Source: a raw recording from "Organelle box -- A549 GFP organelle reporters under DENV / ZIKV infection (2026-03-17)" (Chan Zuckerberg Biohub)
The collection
Live A549 human lung adenocarcinoma cells, each well carrying one GFP-tagged organelle marker, imaged in 3D every 6 h on a spinning-disk confocal in two uninfected wells, a Dengue virus well and a Zika virus well. With the ACTB marker there are 8 Zika fields (well D3), 9 Dengue fields (C3) and 18 uninfected fields (A3, B3). Fields of one well may overlap and are not independent replicates.

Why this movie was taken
It is one Zika field from well D3, not chosen for what it shows; it may be uneventful. Left: GFP-tagged ACTB, a marker for the actin cytoskeleton, as a maximum projection that may not span the cells' whole depth; gamma 0.7, fixed contrast, brightest parts can saturate. Right: label-free phase, one plane. 0.353 µm per pixel. Five frames, at 0, 6, 12, 18 and 24 h after the first; filming began a few hours after virus was added, dose not given. No channel reports which cells are infected. Cells can move, divide or detach unseen between frames. Bleaching, drift and focus are uncorrected.

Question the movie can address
Over 24 h in a Zika-exposed well, what, if anything, changes in the GFP-ACTB signal and in the cells' shape, number and arrangement, and does it differ from uninfected wells?

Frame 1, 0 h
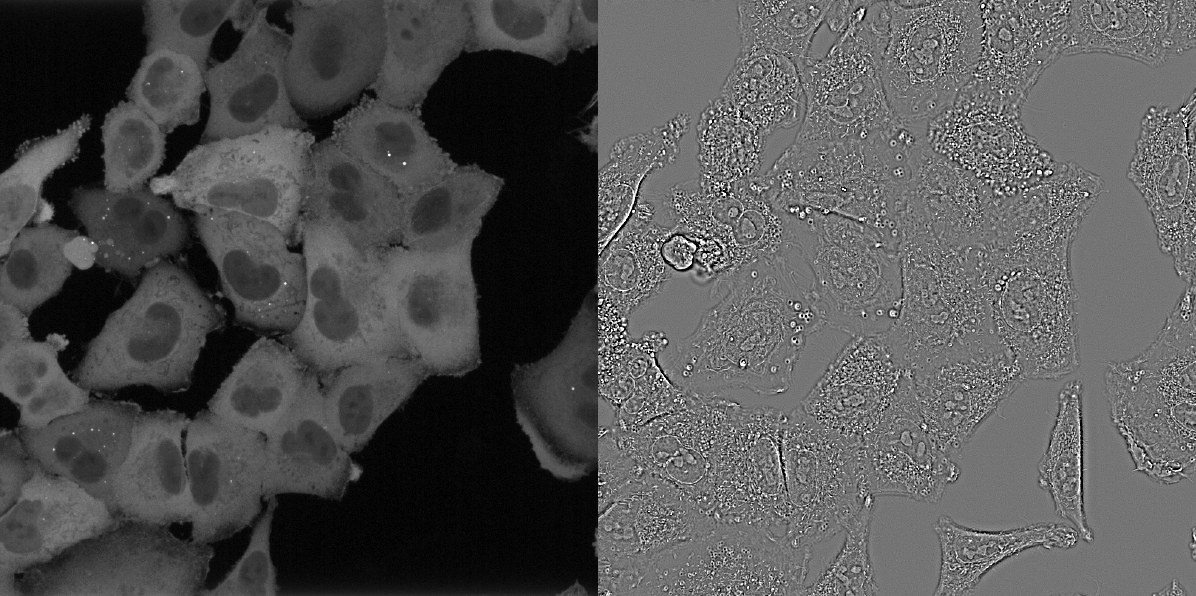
These A549 cells, an epithelial line from lung adenocarcinoma, carry GFP on beta-actin, which cycles between soluble monomers and filaments. Filaments support the cortex, cell contacts and protruding edges, while the monomer pool feeds their growth. Zika enters by endocytosis and copies its RNA on remodelled ER membranes; in other work, infection reorganises the cytoskeleton around these sites and can later round up or kill cells. The experiment asks whether any such change reaches actin or cell shape here.

For now most cells are spread and attached, forming loose epithelial islands with open substrate between them. GFP-ACTB fills the cytoplasm, is weaker in nuclei and shows few distinct stress fibres, so soluble actin probably dominates the signal, although projection can hide thin filaments. Actin-rich microspikes and ruffles stud several free margins, and small unlabelled gaps in the cytoplasm are probably vesicles or other organelles. Scattered bright puncta could be actin patches or tag aggregates. Expression varies, and some cells visible in phase, including two slender ones beyond the island, have almost no GFP. One compact, bright, refractile body may be a dying cell or shed fragment. None of this identifies infection: filming began hours after virus addition, and uninfected A549 cells can look similar.

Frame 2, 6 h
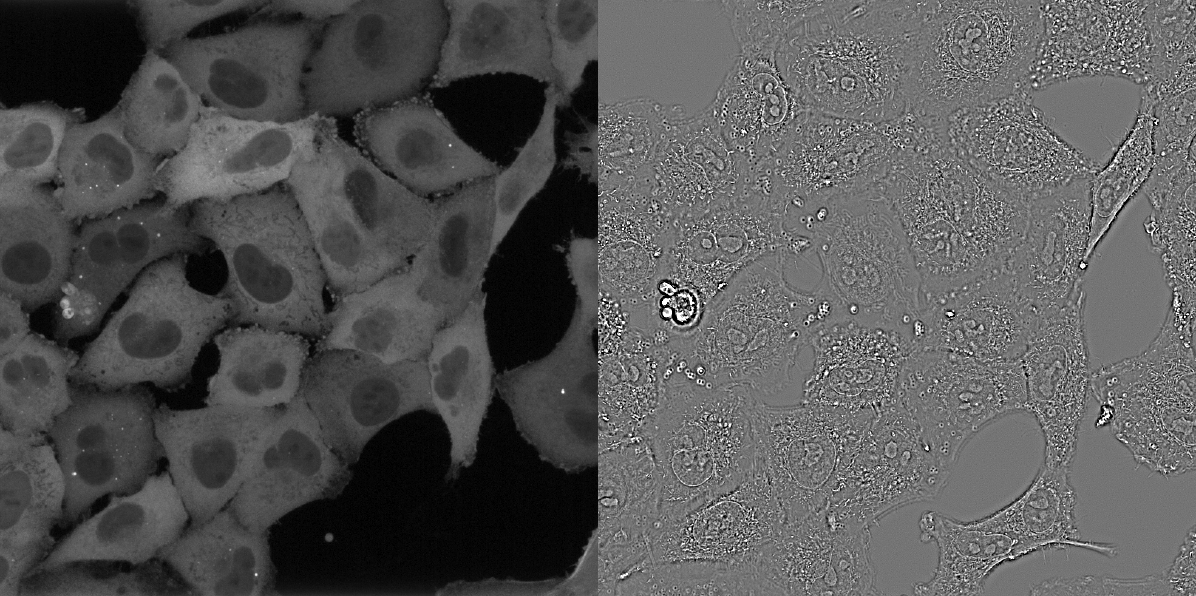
The island is still remodelling as a living epithelium: cells have spread and shifted against one another, narrowing the spaces on its left side, while an elongated cell now bridges part of the open right margin. Actin-driven protrusion and contact adjustment probably underlie this, though six-hour sampling hides the individual steps. The GFP-poor cells below now contact each other and the island, so GFP alone understates cell coverage.

The compact refractile body has become a cluster of rounded, GFP-containing bodies over one end of the dim binucleate cell. This fits a dying fragment breaking up, perhaps being engulfed by that neighbour, but the projection cannot separate inside from on top. Thread-like unlabelled gaps, clearest in well-spread cells, are probably mitochondria excluding soluble actin, which refines the earlier guess of vesicles.

There is no widespread rounding, detachment or actin collapse. That does not exclude infection, and uninfected A549 cells also move and spread this way.

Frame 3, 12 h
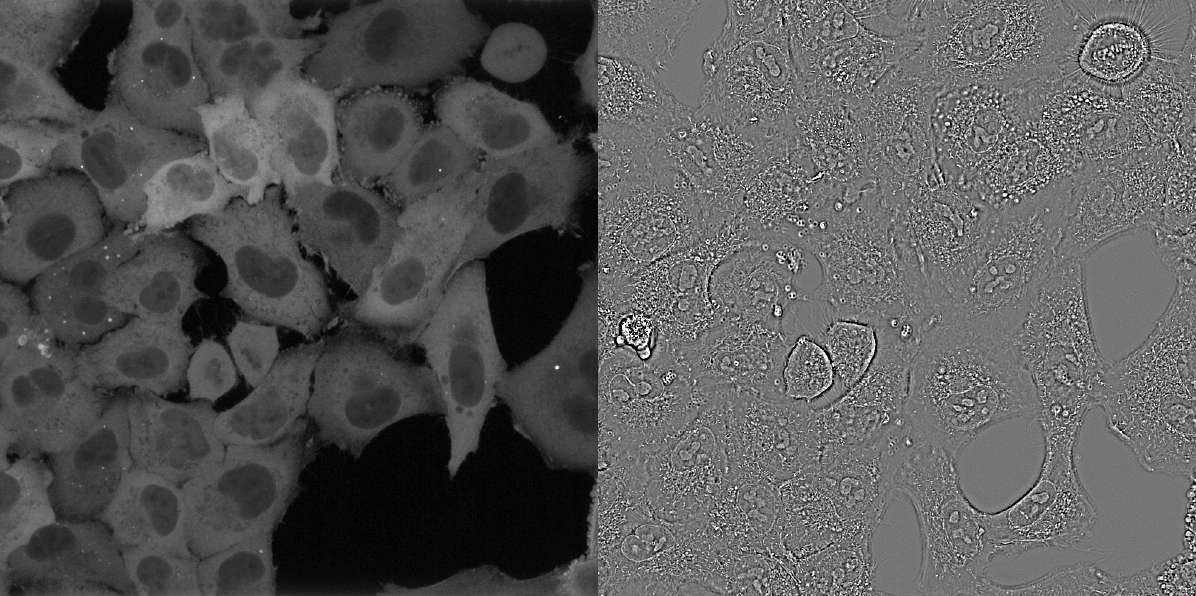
The population is still proliferating. Near the upper right, one cell has rounded up while radial retraction fibres keep it anchored to the substrate. Its cytoplasm lacks a dark interphase nucleus and phase hints at a central plate, so it is probably in mitosis, when cortical actomyosin tension rounds the cell. In mid-island, two compact, facing cells with small, irregular nuclei occupy the place of a lobed-nucleus cell. They are probably daughters just out of division, still respreading amid fine GFP-ACTB-containing fibres. The microspike-edged cell's place now holds two similar cells, suggesting another division, though six-hour sampling missed it.

Spreading and migration have also filled the gap at the island's upper right. The refractile debris is smaller and dimmer in GFP, consistent with continuing breakdown; engulfment remains unproven.

This rounding therefore should not be counted as viral damage. Most cells remain spread, without obvious actin collapse, although dividing cells could still be infected.

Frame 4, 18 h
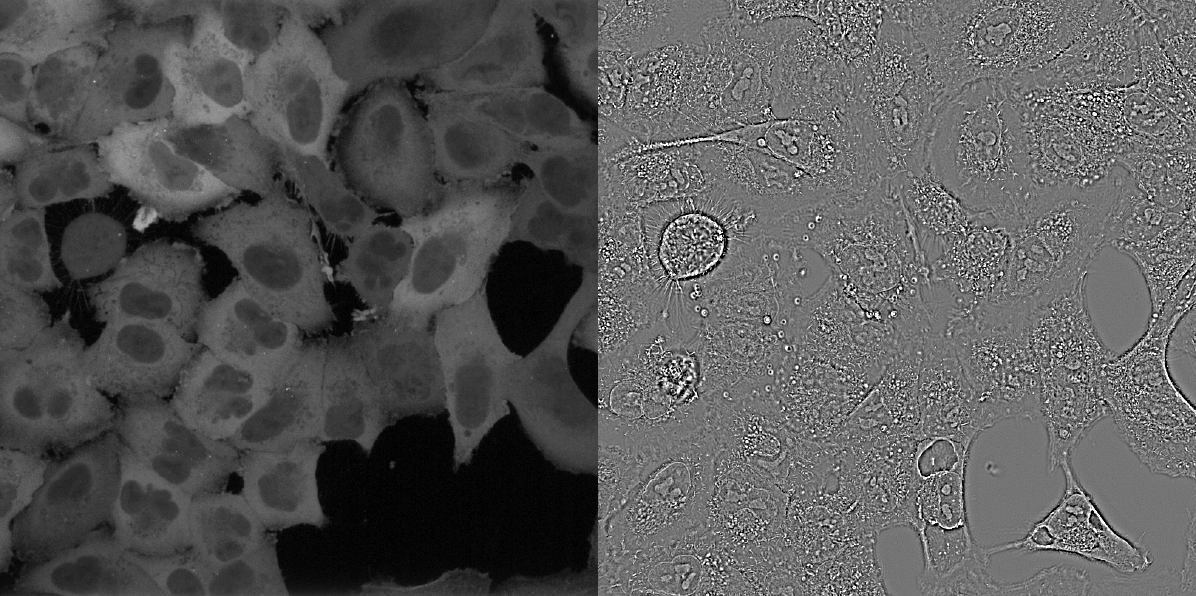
Large, smooth compartments have appeared in the two GFP-poor cells beside the island, the first sign of injury that division cannot explain. Both were spread and free of them at 12 h. One has contracted, and an optically empty, bright-rimmed space about 14 µm across lies against its nucleus, which still shows two nucleoli; the empty body lacks nucleoli, so this is probably one cell with a giant vacuole rather than two daughters. The other, now isolated on thin processes, has smaller ones in its corners. Swollen ER is a plausible origin: Zika can cause ER-derived vacuolation [PMC6971992]. Fluid pockets under a lifting cell could look similar, and infection is unmarked.

Elsewhere cells still cycle through rounding and respreading. Spread cells occupy the place of the cell rounded at 12 h, consistent with completed division, and the compact mid-island pair has given way to spread cells with lobed nuclei. On the left another cell has rounded, probably the dim, punctate binucleate one. It has lost its nuclear shadows and hangs from radial retraction fibres, suggesting mitosis, but without a clear chromosome plate early death remains possible. Its withdrawal has opened gaps, and ACTB-rich clumps at nearby margins are probably ruffles or retracted edges.

The refractile debris persists in phase with little GFP. Widespread actin collapse or cell loss is still absent.

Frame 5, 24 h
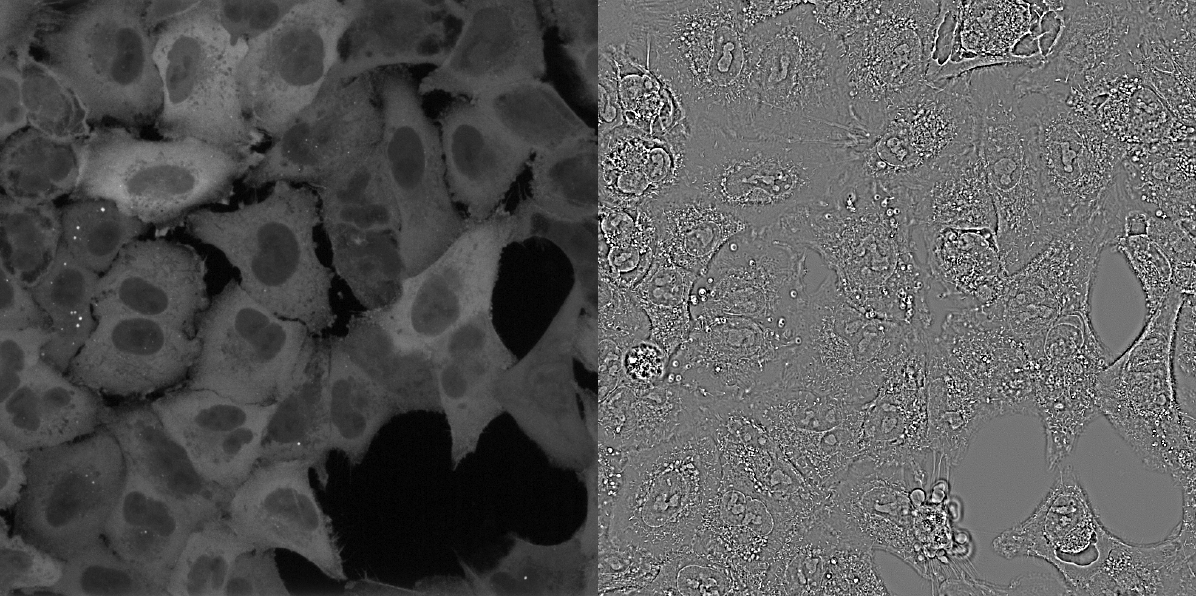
Large vacuoles now distort several cells, including GFP-expressing ones, so cell injury has become the main change. The clearest is at the top of the field, where a cell that was flat and granular at 18 h holds smooth, bright-rimmed spaces up to about 18 µm long that exclude GFP-ACTB. Its cytoplasm and granules are squeezed around the nucleus, leaving a thin ACTB-containing rim. Cells at the left edge show a similar pattern, with GFP-poor pockets around a compact centre; a mid-island cell is compact and mottled, with less certain vacuoles. The isolated GFP-poor cell now has one cup-shaped vacuole beside its nucleus. The vacuolated GFP-poor cell at the island's edge has been replaced by a blebbing cluster on retraction fibres, so it is probably dying.

Actin is displaced here, with no sign that the network as a whole has collapsed. Zika can swell the ER into vacuoles and cause paraptosis-like death [PMC6971992], which fits this appearance; comparable vacuoles are absent from three uninfected fields at this hour but recur in two other fields of this Zika well. That strengthens a viral explanation, although one infected well, no infection label and no ER marker leave the cause and membrane unproven.

The rounded cell on the left probably completed mitosis: two flat, dim cells with single nuclei and the parent's bright puncta occupy its place. Their respreading has closed most of the gap. Most cells remain spread and attached.

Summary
A549 cells use actin filaments to support the cortex, hold contacts, push out margins and round up for division, while soluble monomers supply filament growth. GFP-ACTB mostly fills the cytoplasm here, so it reports cell shape and free margins better than filament organisation. At 0 h the cells form a loose, spread island. By 6–12 h, protrusion and migration have narrowed several gaps. At 12 h one cell is rounded on retraction fibres, probably in mitosis, and a compact pair is probably newly divided; by 18 h spread cells occupy both places. A second cell rounds at 18 h and is replaced at 24 h by two flat, punctate cells, probably its daughters. A refractile dying fragment, present from the start, loses most of its GFP by 18 h. Large, smooth vacuoles appear at 18 h in two GFP-poor cells. By 24 h several more cells, including GFP-expressing ones, have vacuoles that exclude ACTB and crowd the cytoplasm around the nucleus, and a blebbing cluster stands where one of the first vacuolated cells was. Most cells remain spread and attached.

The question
The movie answers this partly. Through 12 h, changes in shape and arrangement fit migration, probable division and respreading. From 18 h vacuoles spread to a minority of cells, displacing GFP-ACTB without general actin collapse. Covered area rises from about 75% to 91%, but cells cross the field edges, so net growth was not measured. Median GFP brightness falls by about 18%, but a second Zika field falls only 5%, and bleaching and changing cell composition are uncorrected, so this is not evidence of actin loss.

Vacuolation is the difference from uninfected wells. At 24 h, two other fields from the Zika well show similar vacuoles and dying cells, while three uninfected fields from two wells show none as large; those controls have mitotic and blebbing cells, so rounding and blebbing alone are not distinctive. The Zika fields are somewhat more crowded (91–96% against 82–86% covered), but this field had few vacuole-like outlines at 12 h when 87% covered, so crowding alone is an unlikely cause. Zika-induced ER vacuolation and paraptosis-like death are known from other work [PMC6971992; PMC7508361], and A549 impedance begins to fall about 24 h after Zika infection as cells round [PMC9431523]. A viral effect is therefore likely, but with one infected well, unblinded scoring and no infection marker it is not proven.

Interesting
1. The vacuoles may be swollen ER, since flavivirus replication remodels that organelle. Confidence in vacuolation is high, in a viral cause moderate, and in ER origin low to moderate, because endosomes or trapped fluid could look similar in one phase plane. Imaging the ER-marker wells every few minutes, then staining for viral envelope protein or double-stranded RNA, would test it.

2. A binucleate cell with ACTB puncta probably rounded at 18 h and yielded two single-nucleus cells. Its two chromosome sets may have merged on one spindle, giving polyploid daughters, and the puncta may have been shared between them. Confidence is low to moderate, because the lineage is inferred. Imaging every few minutes with a DNA label would test it; phalloidin would show whether the puncta are filamentous.

3. The dying fragment lost GFP while remaining refractile in phase. A neighbour may have engulfed and acidified it, quenching GFP, or the protein may simply have leaked or degraded. Confidence in engulfment is low. Z-stacks with membrane and lysosome labels, or a pH-stable tag, would separate these.

